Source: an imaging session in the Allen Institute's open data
# Two ways to collect the same reward: an abrupt switch in mouse motor cortex

For dozens of trials, a patch of motor cortex met each drop of water with much the same pattern of activity. Then, over about ten seconds, one small set of cells fell quiet and another became active. The rules had not changed, the mouse licked at the same rhythm, and water came no faster. Five minutes later, just before the session ended, the old pattern reappeared.

The experiment was meant to train a single neuron, and that neuron did change. But its clearest new activity came just after drinking, when it could earn nothing. The best reading of this session is that the mouse altered how it moved while collecting water, and that a few dozen cells, trained neuron included, changed with the movement.

## The circuit and the task

The cells lie 120 µm deep in primary motor cortex, at the top of layer 2/3. From other work, excitatory neurons in this layer combine input from sensory cortex, frontal cortex and thalamus, excite one another, and drive the deeper neurons that reach the brainstem and spinal cord. In this eight-month-old male mouse, excitatory neurons made the calcium indicator jGCaMP8s, which brightens when a cell fires. Two-photon imaging followed 295 putative cells at 58 frames per second. Activity is given as ΔF/F, the fractional rise above resting brightness.

One cell, the conditioned neuron, controlled a motorised water spout. Each trial began with the spout withdrawing and, 0.18 seconds later, a tone sounding. The brighter the neuron, the faster the spout stepped back towards the mouth. If it completed its 13 or so steps within ten seconds, a lick released water. The next trial waited until the neuron was briefly quiet. In this task mice typically raise the chosen neuron's activity within tens of trials, while most other cells change little (Daie et al., 2026, bioRxiv preprint).

This session held 79 trials in 13 minutes, with short rest recordings before and after. The gain from brightness to spout speed was lowered at about trials 12, 17 and 30, ninefold in all, and then left alone. The experimenter's note, "looks like learning again", suggests a mouse that already knew the task. All measurements below come from this one session.

## The population changes in one step

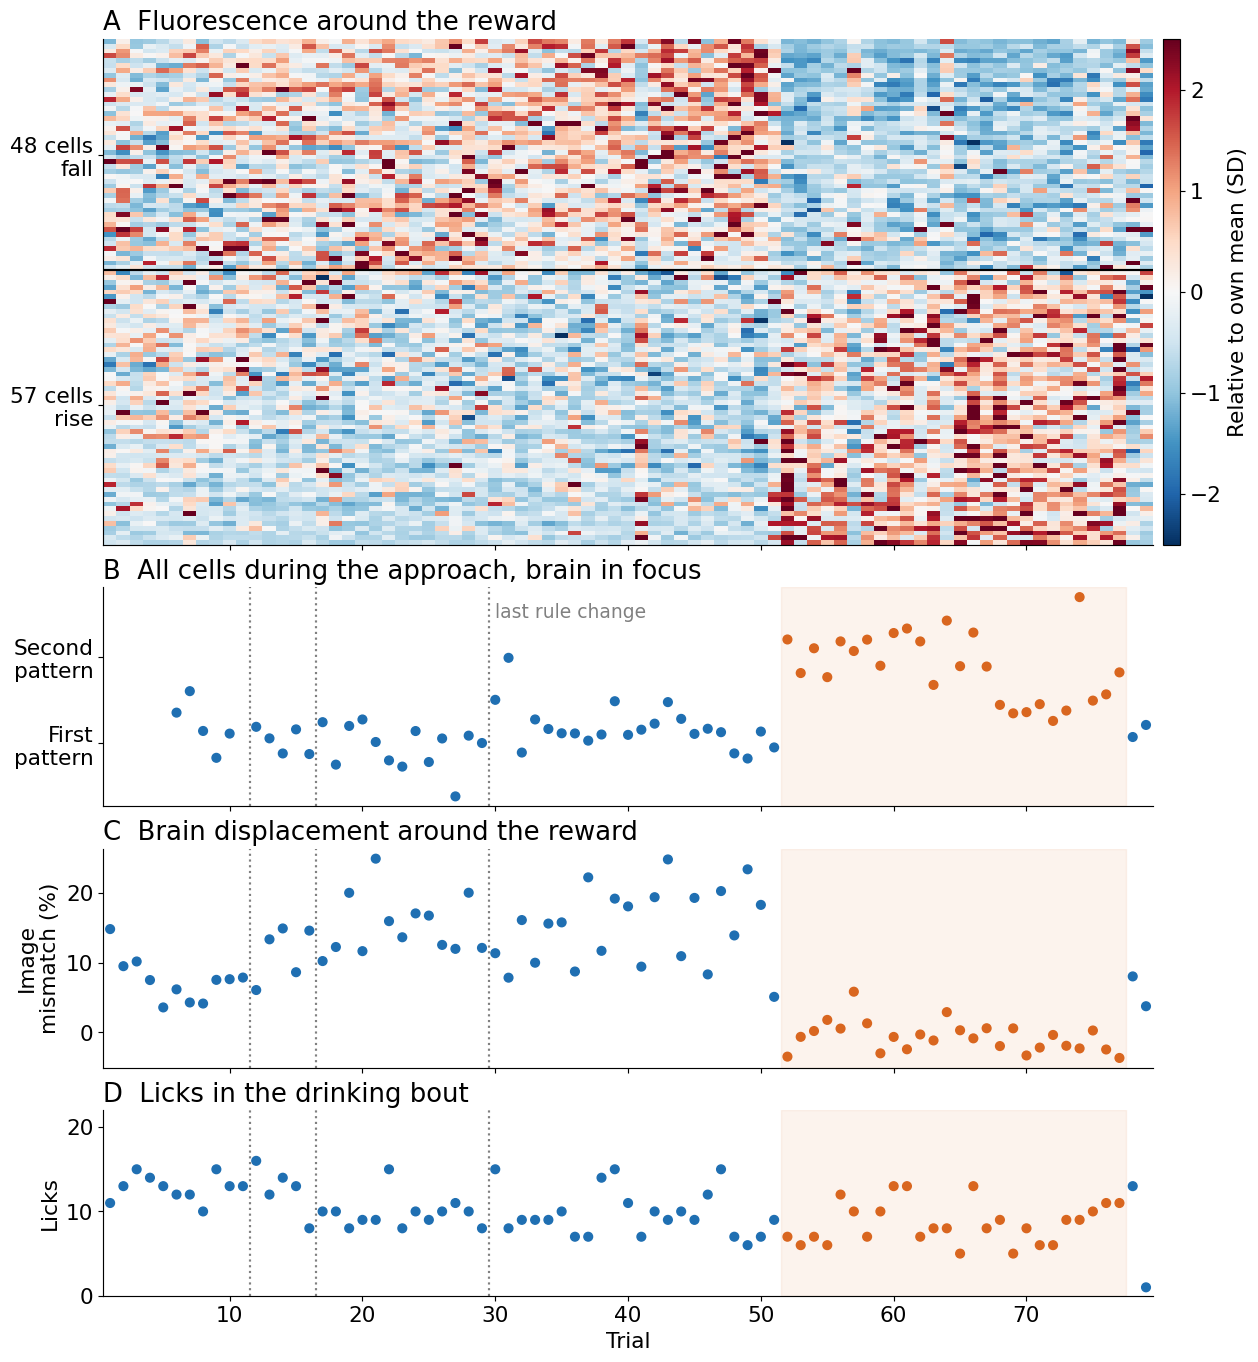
Between trials 51 and 52, more than twenty trials after the last rule change, the pattern of fluorescence changed. In the two seconds around the reward, 48 cells were dimmer on trials 52–77 than on trials 30–50, and 57 were brighter (panel A). That is 36% of the cells, although about half of these probably reflect movement of the brain, as described below. Similar stretches of trials before the switch differed in only 10 to 17 cells. The falling group went from a mean ΔF/F of 0.45 to 0.21, and the rising group from 0.09 to 0.25. The mean of all cells hardly moved, from 0.21 to 0.20. Both groups were scattered across the imaged tissue.

The change was a step. When adjacent blocks of ten or eleven trials were compared, 37 cells differed across the switch. Only 3 differed between the two blocks before it and 7 between the two after it. The last cut in gain, which nearly doubled the wait for water, changed just 5.

The new pattern also filled the seconds when the spout was approaching (panel B, where each trial is scored against patterns taken from other trials). It was much less visible in the pauses between trials, when about 15 cells differed. The switch therefore mainly concerned the times when the animal was active.

Neither state was perfectly held. The second pattern made a brief appearance on trial 31, just after the last cut in gain, and weakened during the approach on trials 68–73. Cells of the first pattern came back at nearly full strength on trials 57 and 64. On trial 78 the population returned to the first pattern, though only one more trial followed.

Such fast reversals are hard to explain by gradual rewiring. More probably both patterns were already available, and a change of input selected between them. Mice are known to pass through discrete performance states under fixed rules, and arousal and uninstructed movements predict those states (Hulsey et al., 2024, Cell Reports).

## One kind of movement disappears at the same moment

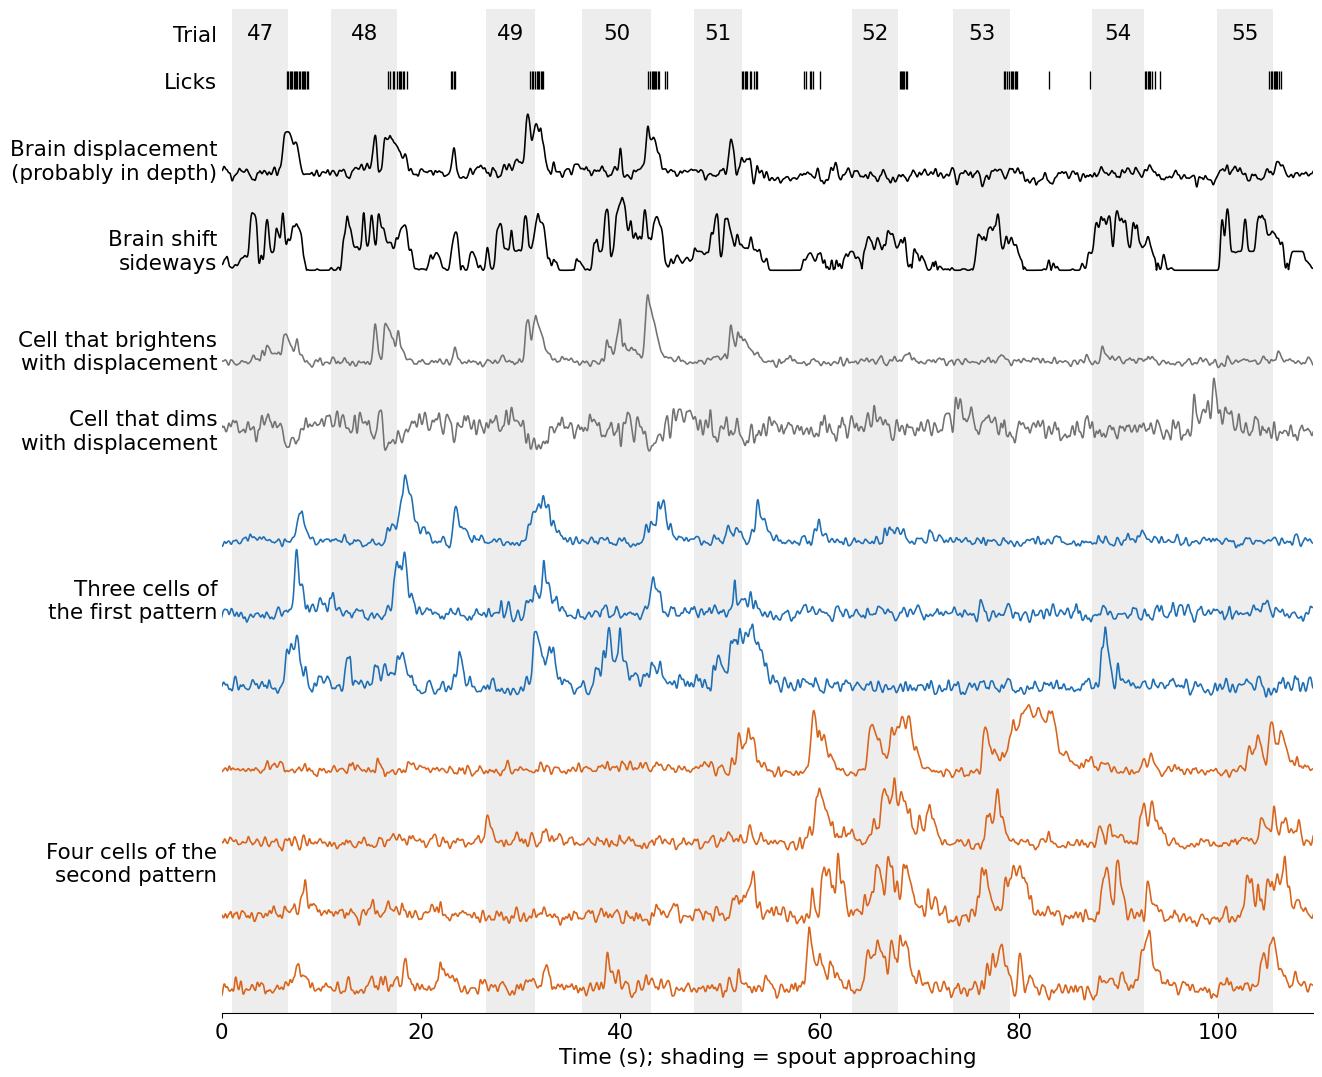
The brain itself gives a clue to what changed. Early in the session it was displaced each time the mouse went for the water, in a way that sliding the image sideways could not undo. Most likely it moved in depth. On trials 30–50, the image's match to its reference fell by an average of 15% around the reward. It fell by more than 5% on all 39 trials from 12 to 50, but on only one of the 26 trials from 52 to 77 (panel C of the first figure). Its largest values in that stretch came on trials 57 and 64, and it came back on trial 78, each time with the first pattern. The mouse had not become still, however. The brain went on shifting sideways in both states.

The traces above, clear examples each scaled to its own range, show the handover. On trial 51 the displacement is smaller and members of both groups are active. A few seconds later the mouse licks again between trials, the brain stays in focus, and the second group dominates.

The tongue's output changed little. Licks came every 124 ms before the switch and every 126 ms after it. Bouts averaged 9.8 and 8.6 licks, and rewards arrived at 5.2 per minute in both periods. The mouse touched the spout before it had fully arrived somewhat less often afterwards, on 46% of trials against 76%, a difference that could be chance (p = 0.07).

Movement in depth can counterfeit neural activity by carrying cells through the focal plane (Ryan et al., 2020, Journal of Physiology), and much of that happened here (grey traces). Of the 48 falling cells, 22 followed the displacement with no delay, which is what an optical artefact would do. Another 22 lagged it, by a median of half a second, as calcium signals from firing could. About three in five of the rising cells had dimmed in step with the displacement, so they would look brighter once it stopped even if their firing stayed the same. Only 17 of the 105 cells kept their change around the reward after a strict allowance for sideways motion, image quality and the glow of the surrounding axons and dendrites, called neuropil.

An artefact is unlikely to explain the whole switch. During the approach, counting only moments when the brain was in focus, 51 cells still differed, and 26 remained after the same allowance. Taking approach and reward together, about 40 cells, one in seven, passed this test, against 5 to 8 between stretches of the same state. The clearest new cells gave separate transients with their own timing. Resting brightness also kept its pattern across the switch (correlation 0.99), so the same cells stayed in view, though a general dimming of about 5% leaves room for a small lasting shift in focus.

My guess is that the mouse first strained towards the spout with its jaw, neck or forelimbs, and then found another posture. The cells that truly changed would then carry commands for those postures, or sensory feedback from them. No video was available to check this. Layer 2/3 can also encode equivalent movements differently in different contexts (Omlor et al., 2019, Nature Communications), so a change of internal state may have contributed.

## The conditioned neuron succeeds without timing its bursts

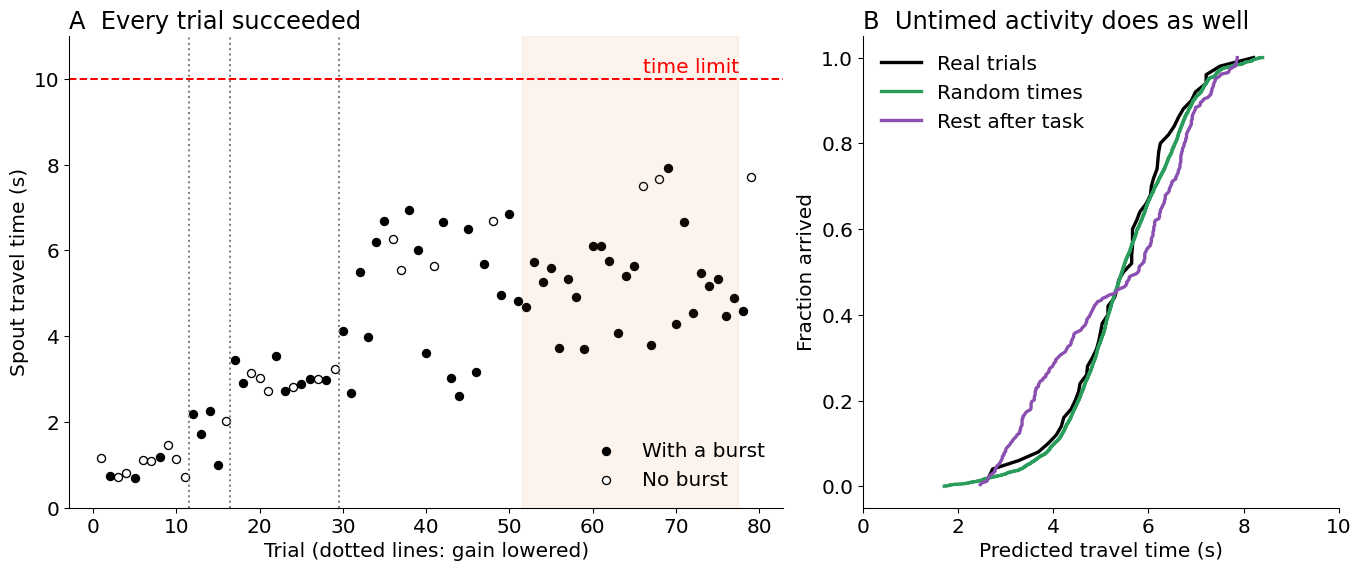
The mouse was rewarded on all 79 trials, but the task asked little of it. The conditioned neuron's signal stood above the level that moved the spout 73% of the time, so the spout crept forward even when the cell showed no clear activity. On 22 trials it arrived without a single burst, meaning a rapid rise of at least 0.6 in ΔF/F. As the gain fell, the median travel time grew from 1.1 to 5.4 seconds, but it never exceeded 7.9.

Bursts did help. At the lowest gain, trips with a burst took a median of 5.3 seconds, against 6.7 for the seven without. The neuron's signal, delayed by about half a second, predicted travel times on held-out trials well (correlation 0.87).

The neuron did not, however, save its bursts for the trip. At the lowest gain the approach occupied 45% of the time and held 37% of the bursts, although the rules themselves lower that share, because bursts shorten trips and prolong pauses. Activity from the real trials predicted a mean travel time of 5.4 seconds. Activity taken from random moments predicted 5.5, and activity from the rest period after the task predicted 5.3. The cell burst 15 to 18 times a minute at the lowest gain, compared with 24 at rest beforehand and 20 at rest afterwards.

One result does favour learning. The neuron's mean ΔF/F during the approach rose from 0.10 on trials 17–29 to 0.29 on trials 30–50, after the last cut in gain (p = 0.02). Its greater activity saved an estimated second or so per trip. But trials 17–29 were a low point, and the rise did not take the cell above its level at rest. The first eleven trials had also averaged 0.29, though mostly because of two of them. Neither approach activity nor travel time improved over the final fifty trials.

One possible reason is a weak teaching signal. Reinforcement needs outcomes that differ according to what a neuron does. Here a burst saved a second or so, and silence never cost a reward.

## Its new response comes after drinking

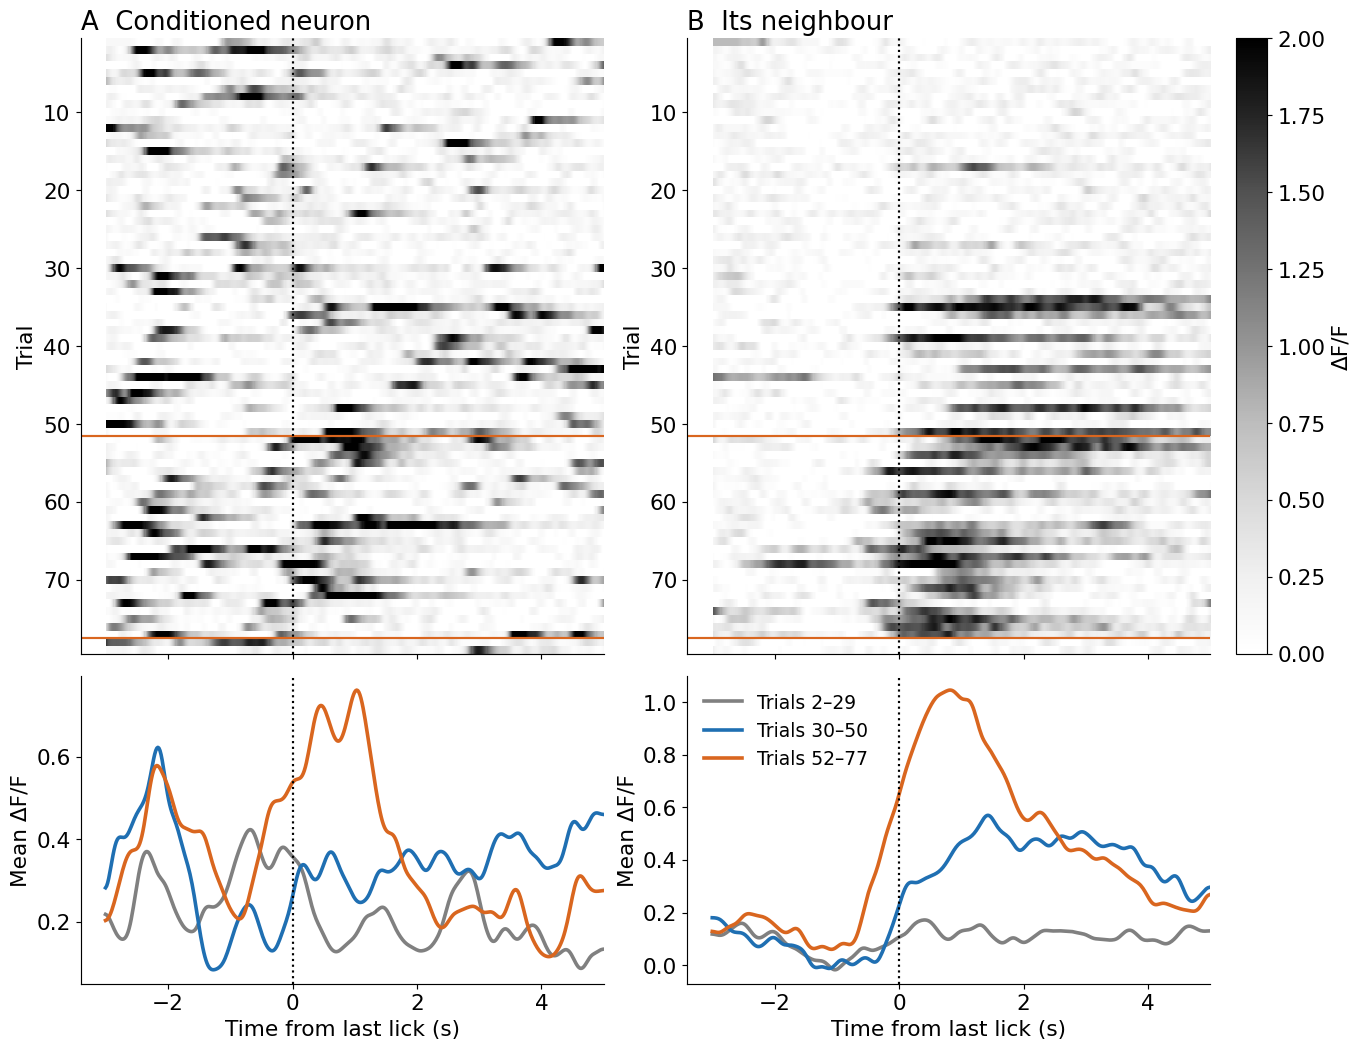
The conditioned neuron took part in the switch at an unhelpful moment (panel A). Between 0.8 and 2.3 seconds after the reward, its mean ΔF/F rose from 0.32 on trials 30–50 to 0.72 on trials 52–77, and the rise survived the allowance for motion and neuropil. Its activity during the approach stayed level, at 0.29 and 0.26. The earlier hump in the figure, about two seconds before the last lick, is expected even from random bursts, because a burst tends to finish the spout's trip.

After the switch, a burst began around the last lick on 17 of 26 trials, where randomly shifted bursts gave about 9 (p < 0.01). Before the switch the count was 7 of 21, close to the chance value of 6. In the second state, bursts also tended to coincide with the brain sliding back towards its resting position. They may even have cost time: the next trial waited for quiet, and larger responses were followed by longer pauses (rank correlation 0.48).

The neuron thus came to mark the end of an action. Release from inhibition as a movement stops could produce this, as could input that signals a return to rest. These mechanisms are guesses, and the time window was chosen after seeing the response. Still, the cell's modest upward trend across the whole session (rank correlation 0.25 with trial number) could easily pass for successful conditioning, although much of the late activity could not move the spout.

## A neighbour stays active for seconds after the last lick

The most striking single cell lay about three cell widths from the conditioned neuron (panel B above). It produced long plateaus of activity that began around the end of drinking and lasted a median of 3.2 seconds, the longest 7.8. It did so on 1 of the first 33 trials, on 8 of the next 17, and on 20 of the 26 trials in the second state. On the two final trials it did not. Its onset also advanced, from 0.7 seconds after the last lick to 0.2 seconds before it.

The plateaus continued while the brain was still, and they came and went between otherwise similar trials, which argues against a motion artefact. They were not light leaking from the conditioned neuron either. The two cells had different time courses, and in the second state their response sizes were not detectably related from trial to trial.

This cell began to change some 18 trials before the population switched, so not everything in the circuit moved in one step. It had also been active for 45% of the rest period before the task, yet was silent throughout the rest period afterwards. It was evidently able to fire all along, and something that varied over minutes decided whether it did. A held posture or a slowly changing level of inhibition could act as that gate. Such cells were rare: only 6 of the 295 were reliably brighter in the pause than in the approach. Counting only clear transients, 2 cells preferred the pause and 41 the approach.

## The body moves long before the first lick

Only 22 cells, about 7%, brightened reliably in the half second after the trial began. The neuropil responded clearly at first, brightening by 13% on the earliest trials, but by only about 4% on trials 52–77. The sideways jerk of the brain at trial onset shrank about sevenfold over the same period, and the two measures varied together from trial to trial (correlation 0.77). The jerk began before the tone, so the withdrawing spout probably set it off. Much of the apparent response to the start signal therefore accompanies the animal's own movement. Habituation could explain the decline. So could the slower spout, since the start signal no longer meant water within a second.

The mouse did not then wait motionless. At the lowest gain the brain began to shift sideways a median of one second after the tone, about four seconds before the tongue touched the spout. In both states it was away from its resting position for about two thirds of the approach, against 12% of the pause.

The displacement in depth came later, and followed the spout's position. On trials 17–29, it began a median of 2.6 seconds after the tone. On trials 30–50, with a slower spout, it began after 3.9 seconds. In both blocks the spout had typically completed 11 of its 13 steps, and the tongue first made contact 0.35 to 0.5 seconds later.

The mouse seems to have sensed the spout coming and made a final effort when it was nearly in reach. It plausibly used its whiskers, since in the published task a pole on the spout gives them that information (Daie et al., 2026). For this circuit, that means signals in the seconds before a lick cannot simply be called preparation. The body was already moving.

## About half the cells have activity tied to the trial

Although few cells answered the start signal, 263 of the 295 (89%) had fluorescence tied to some phase of the trial in at least one of the two states. After the allowance for motion and neuropil, 187 (63%) did. Both figures may overstate firing, because the neuropil around every cell followed the trial and so did the brain's position. Clear transients were tied to the trial in 133 cells (45%), or in 58% if smaller transients were counted too.

The other 162 cells were less active, but mostly not silent. Of these, 135 gave at least five clear transients, and the group's median was 14 over the session, against 36 for the trial-locked cells. Some fired too rarely to reveal a preference. Others may follow movements or inputs that had no fixed place in the trial.

A cell's place in the trial was itself conditional. After the allowance for motion and neuropil, the typical cell's time course agreed modestly between adjacent blocks of about ten trials in the same state (correlation 0.28), and only half as well across the switch (0.15). What a neuron appears to signal in this part of motor cortex can thus depend on which five minutes are observed, even when the task and the rewards stay the same.

